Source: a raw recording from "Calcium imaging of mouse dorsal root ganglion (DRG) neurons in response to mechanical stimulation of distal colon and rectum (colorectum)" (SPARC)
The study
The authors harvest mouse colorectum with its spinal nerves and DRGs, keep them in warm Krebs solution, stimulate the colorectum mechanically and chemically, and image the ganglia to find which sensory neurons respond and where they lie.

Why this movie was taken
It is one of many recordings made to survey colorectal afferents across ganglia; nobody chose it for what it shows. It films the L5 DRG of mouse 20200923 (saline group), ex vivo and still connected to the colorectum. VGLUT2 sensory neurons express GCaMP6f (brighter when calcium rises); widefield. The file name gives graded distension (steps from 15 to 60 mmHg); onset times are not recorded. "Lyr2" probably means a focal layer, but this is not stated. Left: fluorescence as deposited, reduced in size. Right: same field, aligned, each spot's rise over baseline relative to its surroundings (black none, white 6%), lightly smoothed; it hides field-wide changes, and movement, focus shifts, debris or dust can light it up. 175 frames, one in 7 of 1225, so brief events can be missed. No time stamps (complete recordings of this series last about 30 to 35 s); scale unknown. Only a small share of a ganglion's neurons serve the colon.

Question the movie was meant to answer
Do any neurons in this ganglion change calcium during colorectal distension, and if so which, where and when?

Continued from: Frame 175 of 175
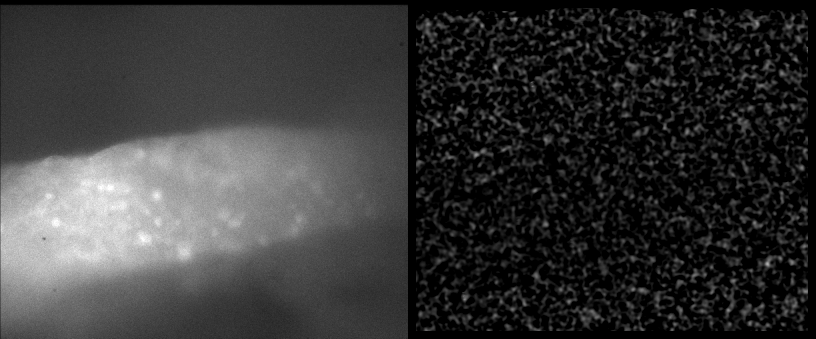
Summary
Colorectal stretch opens mechanosensitive channels in afferent endings. Spikes that reach the pseudounipolar soma open calcium channels, and GCaMP6f brightens; pumps, exchangers and mitochondria then clear the calcium. Times assume a 30–35 s recording.

The ganglion was displaced four times relative to fixed dust, over frames 8–31, 40–64, 73–96 and 105–129. Each plateau lasted about 4–5 s, with rests of about 1.5 s between, and each went farther: roughly 1, 1.3, 1.7 and 2.5 soma widths from the start. It then crept back and lay still from about frame 142. Two other recordings of this ganglion during distension repeat the pattern to within a frame or two. A similar preparation used 5 s steps of 15, 30, 45 and 60 mmHg [PMC6513768], so the displacements probably mark the pressure steps, with the filling colorectum pulling on the nerve.

One patch in the densely packed end, probably a dim or slightly deep neuron, rose by 3–4% over frames 2–7, before the ganglion first moved. It held to about frame 9, faded by frame 25 and did not clearly return. Somata near both margins rose and fell with position, together with bare edge. The neurons ended quiet.

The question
Largely answered for this focal layer: no visible neuron shows a calcium change attributable to distension. The only probable transient began about 1 s before the first displacement, declined during that plateau and did not recur at the three larger ones, so it was probably spontaneous. In another recording of this ganglion, apparently the same spot brightened about 6 s after the last release, which also favours spontaneous firing.

Lower-margin somata brightened in steps and upper-margin ones dimmed in steps. This could pass for pressure coding, but bare edge did the same and all of them reversed with position, so I would not count it. Somatic transients last 1–2 s in similar recordings [PMC6513768], so sampling one frame in seven should not hide strong firing in focused cells. Weak firing masked by movement, and responders at other depths, could be missed. Pressure itself was not recorded; its timing is inferred from movement.

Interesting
1. The one active neuron was inconspicuous at rest and fired outside the steps. Active cells may be overlooked if somata are chosen by brightness, and such a transient could be miscounted as a distension response without pressure timing. That it is a neuron is likely; that it serves the colon is unknown. Every-frame traces, unstimulated recordings and pelvic nerve stimulation would test its identity and input.

2. Steadily bright somata differed greatly from their neighbours yet gave no convincing transients. They may express more GCaMP6f, hold more resting calcium or lie nearer focus. The difference is clear; its cause is uncertain. A calcium-independent reference fluorophore, calibration with ionomycin and calcium chelation, and high potassium to check excitability would separate these.

3. The ganglion reported distension mechanically while its visible neurons stayed silent. L5 holds under 1% of lumbosacral colorectal afferents in a similar preparation [PMC6513768], so silence is expected, and its axons seem to tolerate this pull without widespread ectopic discharge. The graded movement is certain and its link to pressure is likely. Synchronised pressure and gut video, sham steps with the nerve slackened or fixed, and controlled nerve tugs with electrical recording would test both ideas.

